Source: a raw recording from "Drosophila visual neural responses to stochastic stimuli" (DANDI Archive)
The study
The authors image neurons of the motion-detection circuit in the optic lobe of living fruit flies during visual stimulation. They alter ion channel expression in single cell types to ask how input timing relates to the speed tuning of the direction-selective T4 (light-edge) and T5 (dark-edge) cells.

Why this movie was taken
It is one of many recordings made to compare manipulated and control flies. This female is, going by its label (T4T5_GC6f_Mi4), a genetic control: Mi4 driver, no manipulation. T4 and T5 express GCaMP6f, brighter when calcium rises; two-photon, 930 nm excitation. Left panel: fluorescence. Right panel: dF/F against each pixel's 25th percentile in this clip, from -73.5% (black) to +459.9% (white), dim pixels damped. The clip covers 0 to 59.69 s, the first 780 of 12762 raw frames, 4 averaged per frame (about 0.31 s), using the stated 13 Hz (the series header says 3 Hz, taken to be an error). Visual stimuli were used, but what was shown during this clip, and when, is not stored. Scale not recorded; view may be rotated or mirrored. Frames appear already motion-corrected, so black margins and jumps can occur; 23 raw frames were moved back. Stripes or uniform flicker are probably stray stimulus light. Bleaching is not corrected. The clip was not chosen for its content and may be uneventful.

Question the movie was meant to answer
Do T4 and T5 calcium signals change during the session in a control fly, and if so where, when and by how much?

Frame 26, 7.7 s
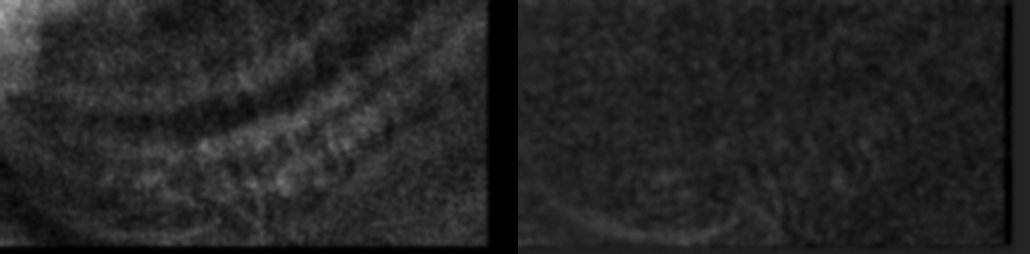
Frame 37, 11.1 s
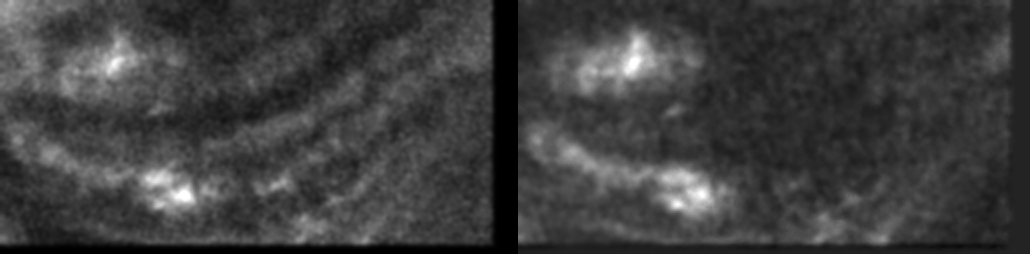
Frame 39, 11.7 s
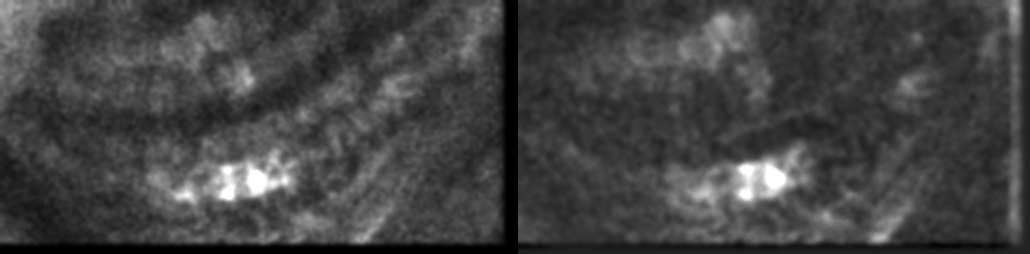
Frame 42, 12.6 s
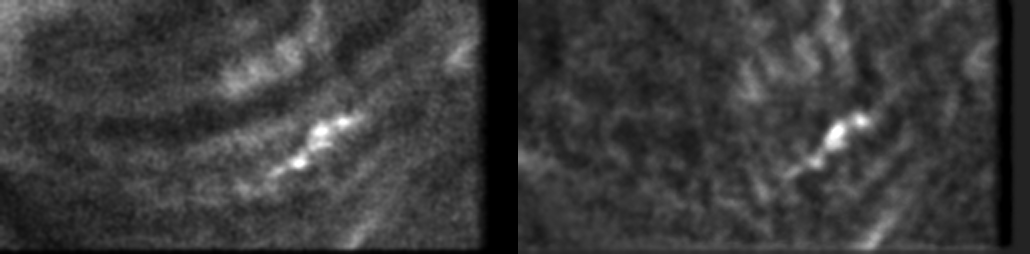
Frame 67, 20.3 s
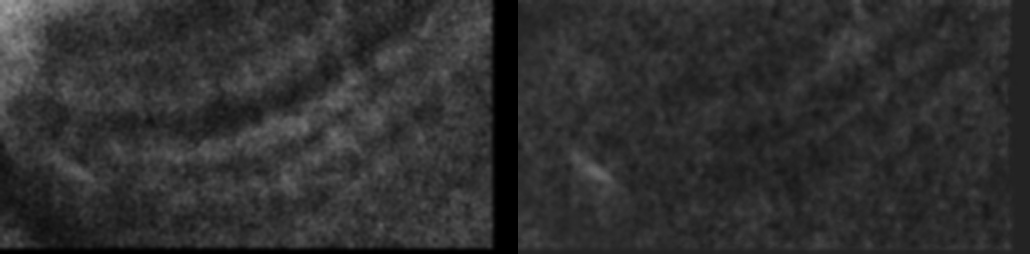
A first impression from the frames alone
One small focus beside the gap reappears at the same place at the start of each brightening, whichever way the edge then travels. The close-ups show a weak compact focus at nearly the same position at 8.3 s (barely at 7.7 s), 32.3 to 33.8 s and 57.8 to 58.5 s. It is not evident at 20.3, 22.2, 45.2 or 45.8 s, around the two darkenings. It precedes the travelling front by about two seconds, and the later front runs one way after 8.3 and 57.8 s but the other way after 33.8 s. T4/T5 are known to respond weakly to non-directional flashes, so a repeatable response tied to light onset, apparently independent of travel direction, would be worth explaining. Inference: it may be a locally driven T4 terminal or an ON-responsive neurite; repeatable tissue movement could also bring it into focus.

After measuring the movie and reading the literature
A few spots answer brightening before the wave
In one control fly's motion-detection circuit, one tiny spot and about three others lit up at 3 of 3 apparent brightenings, about three seconds before the main activity wave, while most other spots that lit at a brightening did not repeat; what was shown on the screen is unknown.

T4 and T5 cells report the direction of moving light and dark edges and respond weakly to brightness changes without motion. What was on the screen during this clip is not stored, so no test here can say whether the brightenings were uniform flashes. That limits everything below to timing and place.

The focus is real. It rises at 3 of 3 brightenings and 0 of 2 starts of darkening, at one place within 5 displayed pixels. Rises of 320 to 385 raw units compare with at most 68 in 36 quiet windows. Lateral shifts up to 6 px cannot produce it, displacement and background light explain 3 to 7% of the trace, and it brightens more than its ring. Depth movement cannot be tested directly in one plane; static layer correlation at onsets lies within the quiet range.

It is not alone, and it is not typical. Under one automatic rule, 8, 15 and 11 sites brighten at the three onsets and 4 do so at all three; 300 random triples of windows never gave more than 1. So a few sites repeat, but most do not. The focus and a branched process about 80 to 95 px away rise nearly together, faster than a front would cross that distance, which suits a flash. Yet the active region drifts rightwards at about front speed in two cycles and the light rises in two steps, which suits an edge crossing another part of the visual field. About three seconds later the focus and its band respond to right-to-left fronts, light and dark, so the focus is not blind to darkening.

In other flies, a second control of the same genotype has 4 repeated sites and a third has 1, which is weak because of motion and because it vanishes with onsets picked by eye; three recordings have none.

The source paper could not be read. The nearest paper opened shows that control T4 cells hardly respond to full-field flashes and that blocking C2 or C3 unmasks a strong ON response (PMC13211874); single T4 processes also answer local flicker (PMC4978522). A few weakly suppressed ON sites would be an ordinary extension. I put that at about 50%, with an unseen first phase of motion at about 37%. What would be new is the fixed identity of those sites; three onsets without a stimulus log do not establish it.

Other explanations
1. First phase of a moving stimulus, such as an edge in another direction or part of the visual field, crossing these cells' receptive fields: about 37%. For: centroid 231 to 395 (cycle 1) and 158 to 365 (cycle 2), near front speed; different sites light in different cycles; two-step light. Against: near-synchrony of focus and process; small drift in cycle 3.
2. Depth movement bringing a process into focus at each brightening: about 6%. Cannot be tested directly in one plane. Against: static correlation at onsets is within the quiet range, and worse-correlated quiet frames never exceed 502.
3. Off-target labelled cell with ON responses: about 5%; not testable.
4. Stray light: under 2%. Against: local after ring subtraction, exceeds ring gain, survives background regression.
These shares are judgements, not computed.

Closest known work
Nearest: PMC13211874 (passages opened). GCaMP6f in T4/T5 axon terminals, full-field ON/OFF flashes: control T4 and T5 hardly responded; blocking C2 or C3 made T4 in all four layers respond strongly to light onset. Same: T4 can carry a suppressed, non-directional ON response. Differs: known flashes and averaged ROIs. Left as new: a few fixed sites repeating over 3 onsets in an unmanipulated fly, if the onset is a flash.
PMC4978522 (passages opened): single T4 processes respond to local flicker, strongly with small spots or short bars; controlled stimulus.
PMC8371135 (passages opened): T5 did not respond to ON bars, which favours T4. PMC10522332 (passages opened): ROIs sorted into T4 or T5 by light or dark edges. PMC5047565 (passages opened): direction maps with non-selective regions; gratings only. PMC5582866 (opened, search words not found).

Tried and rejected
Lateral displacement and stray light as causes. Chance recurrence: 300 random window triples in the main movie never gave 4 repeated sites, maximum 1. Uniqueness of the focus: rejected. Later front entering from opposite sides: not favoured, since onset order does not reverse with it. First neurite trace at x 287, y 160 missed the process; sites on it were then measured. First automatic onset rule failed in the main movie (onsets 27, none, none) and was replaced by the rule; the script in a check also stopped on an indexing error.
Projection, averaging and excerpting: one plane, so no projection; depth is untested. Each frame averages 4 raw frames (0.31 s), so differences under one frame are interpolated. The dF/F panel was not used for measurement; traces come from the fluorescence panel, with fixed contrast inverted and 8-bit clipping near 3636 that affects front peaks, not the onset peaks. Only 780 of 12762 frames are here, so 3 onsets is the whole sample.

